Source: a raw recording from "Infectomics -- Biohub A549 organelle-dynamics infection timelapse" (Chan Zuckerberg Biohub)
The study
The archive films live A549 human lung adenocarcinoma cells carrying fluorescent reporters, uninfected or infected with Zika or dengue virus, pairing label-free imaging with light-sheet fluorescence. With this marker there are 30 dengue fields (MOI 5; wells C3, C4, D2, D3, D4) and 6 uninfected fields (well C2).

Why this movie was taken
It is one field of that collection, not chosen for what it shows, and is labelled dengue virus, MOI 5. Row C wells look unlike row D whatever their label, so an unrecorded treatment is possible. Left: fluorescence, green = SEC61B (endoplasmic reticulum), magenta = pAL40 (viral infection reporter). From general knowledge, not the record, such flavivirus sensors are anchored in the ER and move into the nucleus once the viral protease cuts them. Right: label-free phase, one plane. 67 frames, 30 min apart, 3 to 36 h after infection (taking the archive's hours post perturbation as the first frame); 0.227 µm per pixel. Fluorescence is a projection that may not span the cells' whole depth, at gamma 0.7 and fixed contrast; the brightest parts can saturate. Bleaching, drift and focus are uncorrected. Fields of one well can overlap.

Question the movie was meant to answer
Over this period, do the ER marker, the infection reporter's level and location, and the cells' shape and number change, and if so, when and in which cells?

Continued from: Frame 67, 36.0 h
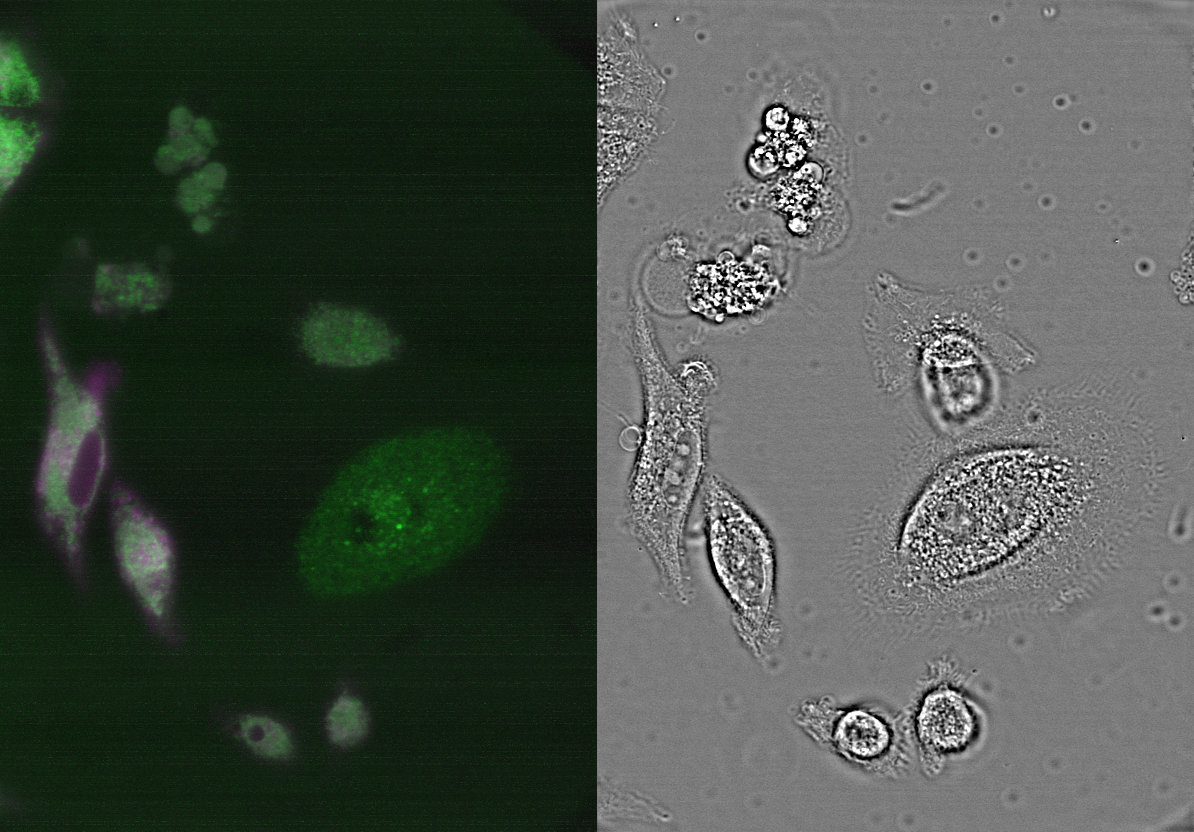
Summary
SEC61B marks the ER, where dengue would translate and cleave its polyprotein. If pAL40 is a typical sensor, viral protease would release it into nuclei, from about 8 h in a published dengue sensor [PMC9640912]. That was never seen: several nuclei already held pAL40 at 3 h, and none convincingly gained it. Instead, the cells migrated, divided and died. The larger cell of the vesicle-rich pair rounded by 4.5 h, never divided, blebbed as if apoptotic at 19 h and lost membrane integrity around 22–24 h. Its partner divided by 11 h, but both daughters blebbed and collapsed by 13 h, probably through apoptosis. The slender cell divided between 9 and 10 h, and the cell below the giant one by 15.5 h; the edge cell probably divided by 29.5 h. Slender daughters kept extending pAL40-rich fronts, with ER lagging behind, so some sensor probably lies outside the ER. Meanwhile the giant cell, the smaller binucleate cell and the lower sisters drew their ER-filled bodies inward. Stress, weakened adhesion or an unrecorded treatment could explain this.

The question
Largely answered. Shape and number change: three certain divisions, one probable one and three deaths (both daughters by 13 h, the long-rounded cell from 19 h). The giant cell loses about three quarters of its SEC61B signal by 12 h; its ER area then shrinks from about 2,340 µm² to 1,140 µm² at 36 h and becomes more punctate. The edge cell's SEC61B brightens only briefly, about 7–13 h, as more of the cell comes into view. pAL40 fades more than 20-fold in the smaller binucleate cell and about 6-fold in the lower lineage, but the slender lineage holds both reporters nearly steady from 9 to 36 h. Bleaching alone would not spare one lineage, so cells probably differ in reporter synthesis or turnover. Nuclear pAL40 stays at or below its starting level relative to cytoplasm, apart from changes explained by cell shape and mitosis. In dengue well D3 most nuclei are strongly pAL40-filled by 15–19 h; this field instead resembles uninfected C2 fields and the row C dengue well C4, where nuclei also stay unfilled and both reporters fade. No productive infection is detected; a failed or blocked infection, or an unrecorded treatment of row C, cannot be separated here.

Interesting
1. Unrelated cells end with thick, ER-filled bodies and thin, SEC61B-poor skirts, clearest in the giant cell, where the retraction starts at about 12 h. Rising contractility or microtubule loss could draw the ER inward. The pattern is secure, the cause a guess. Uninfected C2 fields also contain compacted cells with beaded or blebbed margins, so dengue is not needed. Image tubulin and actin with and without ROCK inhibition.

2. Paired pAL40 spots stayed with one nucleus of the smaller binucleate cell from about 24 to 33 h, while diffuse nuclear signal stayed low; similar spots lay in its nuclear outlines at 3–10 h. They might be sensor aggregates in the nucleus or in an envelope fold. Confidence is moderate that they are nucleus-bound, low that they are inside. Use confocal stacks with lamin staining and a cleavage-resistant sensor.

3. Every cell of the vesicle-rich pair's lineage died: one after about 14 h of rounding without division, and the other's two daughters almost together within about 2 h of dividing, whereas the slender daughters survived. Inherited damage or faulty mitosis could cause this; confidence is low from one pair. Track many lineages with histone and caspase reporters, then stain for dengue antigen.

